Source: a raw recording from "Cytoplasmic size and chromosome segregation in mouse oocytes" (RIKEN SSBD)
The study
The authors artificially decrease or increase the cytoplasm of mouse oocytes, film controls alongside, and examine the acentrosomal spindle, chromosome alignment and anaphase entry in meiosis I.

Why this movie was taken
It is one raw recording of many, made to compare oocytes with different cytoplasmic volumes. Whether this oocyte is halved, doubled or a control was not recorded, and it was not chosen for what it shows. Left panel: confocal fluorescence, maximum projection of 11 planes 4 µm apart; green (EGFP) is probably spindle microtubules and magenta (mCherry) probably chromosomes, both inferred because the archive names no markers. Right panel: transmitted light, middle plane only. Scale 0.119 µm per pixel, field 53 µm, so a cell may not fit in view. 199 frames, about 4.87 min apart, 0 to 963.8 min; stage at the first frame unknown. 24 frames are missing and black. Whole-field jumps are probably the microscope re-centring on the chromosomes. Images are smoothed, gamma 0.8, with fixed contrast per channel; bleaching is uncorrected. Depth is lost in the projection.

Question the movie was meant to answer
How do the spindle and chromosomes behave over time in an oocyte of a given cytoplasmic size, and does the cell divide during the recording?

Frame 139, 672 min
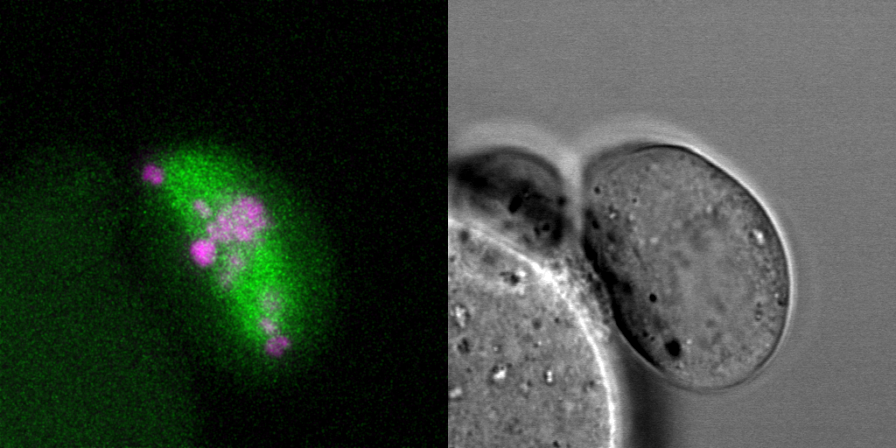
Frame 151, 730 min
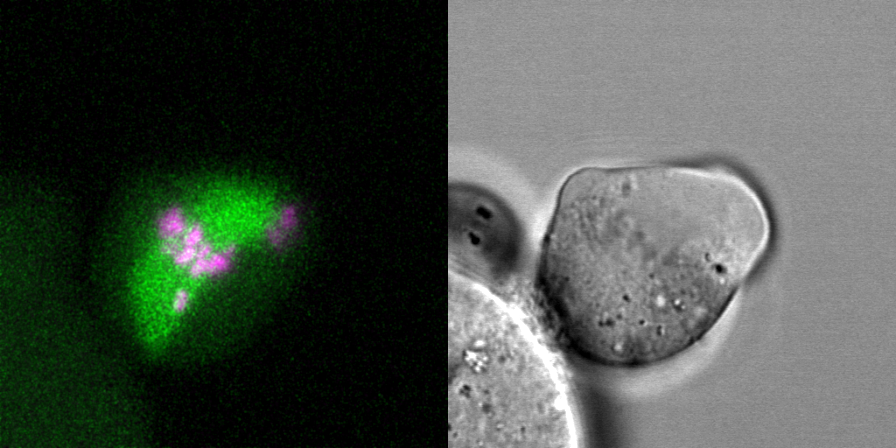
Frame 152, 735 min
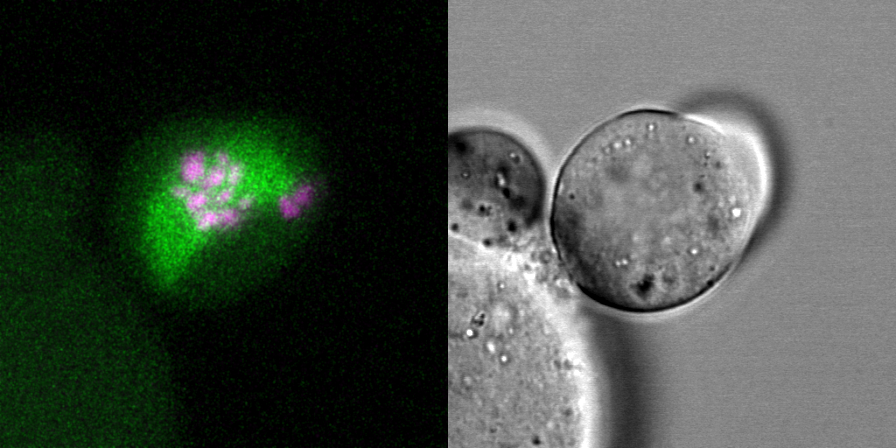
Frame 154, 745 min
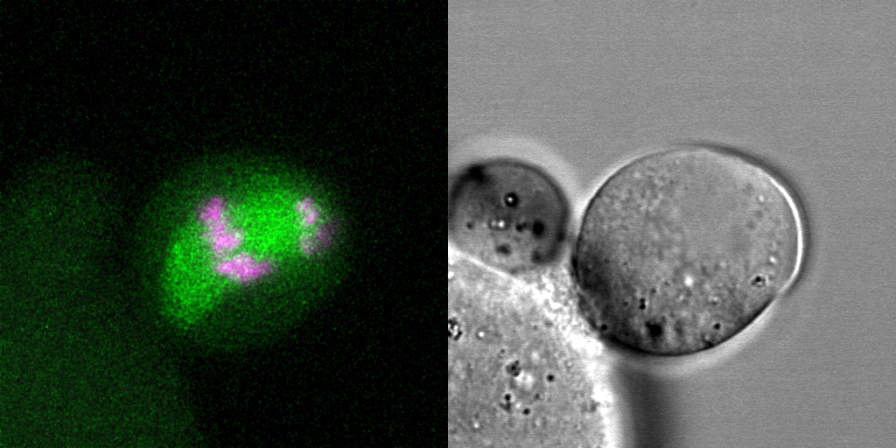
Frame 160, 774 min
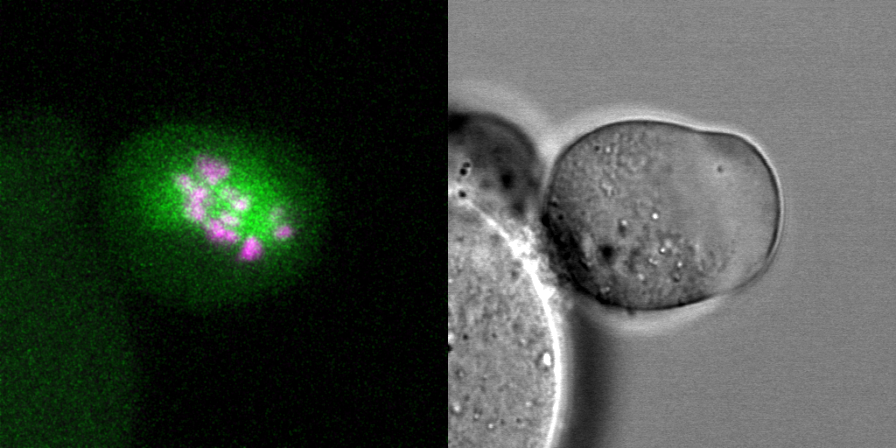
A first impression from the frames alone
The polar body builds a spindle as long as the oocyte's in a far smaller cell. The notes measure the oocyte's meiosis I spindle at about 28 µm and the polar body spindle at about 30 µm at 691-711 min, inside a cell only about 34 µm long. Treated as spheres of about 62 and 27 µm, the polar body holds roughly a twelfth of the oocyte's volume. This is a within-movie comparison relevant to the study's question, and simple scaling of spindle length with cytoplasm would predict a shorter spindle. Inference: the polar body inherited half of a concentrated spindle, so its supply of spindle components may exceed its volume share. Alternatively, chromatin sets the length and the cell merely limits it.

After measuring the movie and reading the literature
Polar body spindle briefly matches oocyte's in length
In one mouse oocyte recording, the tiny discarded daughter cell (the first polar body) had a spindle that for about half an hour looked as long as the oocyte's own earlier spindle, but it was much thinner, it later shrank to little over half that length, and three other recordings did not show the same thing.

What could not be tested comes first. Only maximum projections exist, so true spindle length and total tubulin are unknown, and nothing was perturbed. The finding rests on one polar body; none of three other recordings repeats it.

After meiosis I this oocyte sheds a first polar body of about 8,600 µm3, roughly a fifteenth of its own volume. Both cells rebuild a microtubule array around their chromosomes. The first reader noticed that the polar body's spindle grew as long as the oocyte's earlier one.

In projection that is correct. At frames 141-147 it measures 27.7 µm, against 25-27 µm for the oocyte's metaphase spindle in the windows used, and the match with late metaphase does not hinge on threshold. It is one continuous spindle with a central plate and chromosomes at both ends.

Three facts weaken the title. Length is kept but size is not: width is about 8.5 instead of 14-15 µm, with under half the volume. The length is a passing peak, at least 24 µm in 13 of 78 frames, settling at 14-17 µm as the cell rounds up. And the oocyte's spindle itself ranged from about 18 to 34 µm in projection, so tilt could have helped produce the match; peak to peak, the polar body's is shorter.

Spindle and cell lengthen and shorten together, with no clear leader. That is seen; whether the spindle pushes or the cell stretches is untested.

A fairer comparison is within the same frames. At 97-104 the polar body array is longer in 5 of 8 frames, shorter in 3, and brighter in all 8; its free tubulin signal is 11-28% lower. So in this cell projected length does not simply follow volume. An inherited share of spindle material is a reasonable inference, not a result. Depth could bias the brightness.

The other recordings speak against generality. In other4 the polar body array is shorter and dimmer than its sister in 7 of 7 frames. In other2 it is a disorganised mass, longer in ten frames and then shorter in six. In other3 the polar body is huge and its array joins the oocyte's.

Beyond its abstract the source paper could not be read. The nearest paper opened, PMC4728387, already concludes that mammalian oocyte spindle size follows cytoplasmic components and not volume, and reports fixed mouse meiosis I spindles near 36 µm, which keeps foreshortening open. What remains new is one live polar-body example, worth a 3D repeat.

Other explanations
1. Chromatin or intrinsic microtubule dynamics set length. For: sister arrays with half the chromosomes each have similar length here. Against: PB length varies twofold (about 14-28 µm) without visible chromatin loss; other4 sisters differ. 0.25.

2. The MI spindle is foreshortened and truly longer. For: depth is lost; apparent MI length falls to 18-21 µm in frames 29-38; fixed mouse MI spindles measured 36.2 ± 5.0 µm (PMC4728387). Against: length holds within about 1.5 µm in the windows used; methods differ. That MI is over 20% longer in 3D: 0.35. This would remove 'as long as'.

3. Two masses, not one spindle. Against: continuous profile and central plate. 0.05.

4. Cell elongation stretches the spindle, or the spindle props the cell open. For: joint rise and fall, and axes within 7 degrees in the frames printed at 141-147. Neither direction is favoured by lag. Explains the peak, not the 14-19 µm baseline. 0.7 for either direction.

5. Abortive anaphase-like elongation. For: chromosomes at both poles. Against: the central plate persists and the array shortens without dividing. 0.15.

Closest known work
Nearest, passages opened: PMC4728387 (Wang 2016). Nuclear exchange between mouse and pig oocytes; it concludes that ooplasmic components, not cytoplasmic volume, set meiotic spindle size (mouse MI 36.2, MII 30.5 µm). Same: length need not follow volume. Different: fixed whole oocytes of two species. Left as new: one live example in a polar body, with a reversible change of length alongside cell shape.

PMC8774166 (opened): review of spindle scaling, with an upper limit in large cells and shortening in small ones; the contrary expectation. No polar-body data in the passages read.

PMC4004590 (Hazel 2013; could not be opened; known only as cited in PMC4728387): cytoplasmic volume can drive Xenopus spindle scaling.

PMC6168559 (opened): anaphase I spindle length and large PBs after Mos depletion; no later PB spindle in the passages read.

PMC12800424 (opened): DNA-to-cytoplasm ratio in mouse embryos; no PB spindle measurement in the passages read.

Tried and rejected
Two separate masses: rejected by axial profiles. Threshold choice as cause: ranking against late MI kept at three cut-offs. Clipping: negligible. A general claim that the PB array equals or outshines its sister: rejected, other4 shows the reverse in 7 of 7 frames. Lag between spindle and cell length: no clear order. Discarded: oocyte circle fits at 80-90, spoiled by the PB; arrays cut by the image edge; ring cytoplasm values in small PBs, which may lie outside the cell. Could not be run: 3D length, summed tubulin signal, perturbation of cell shape, longer following of PBs in other movies.

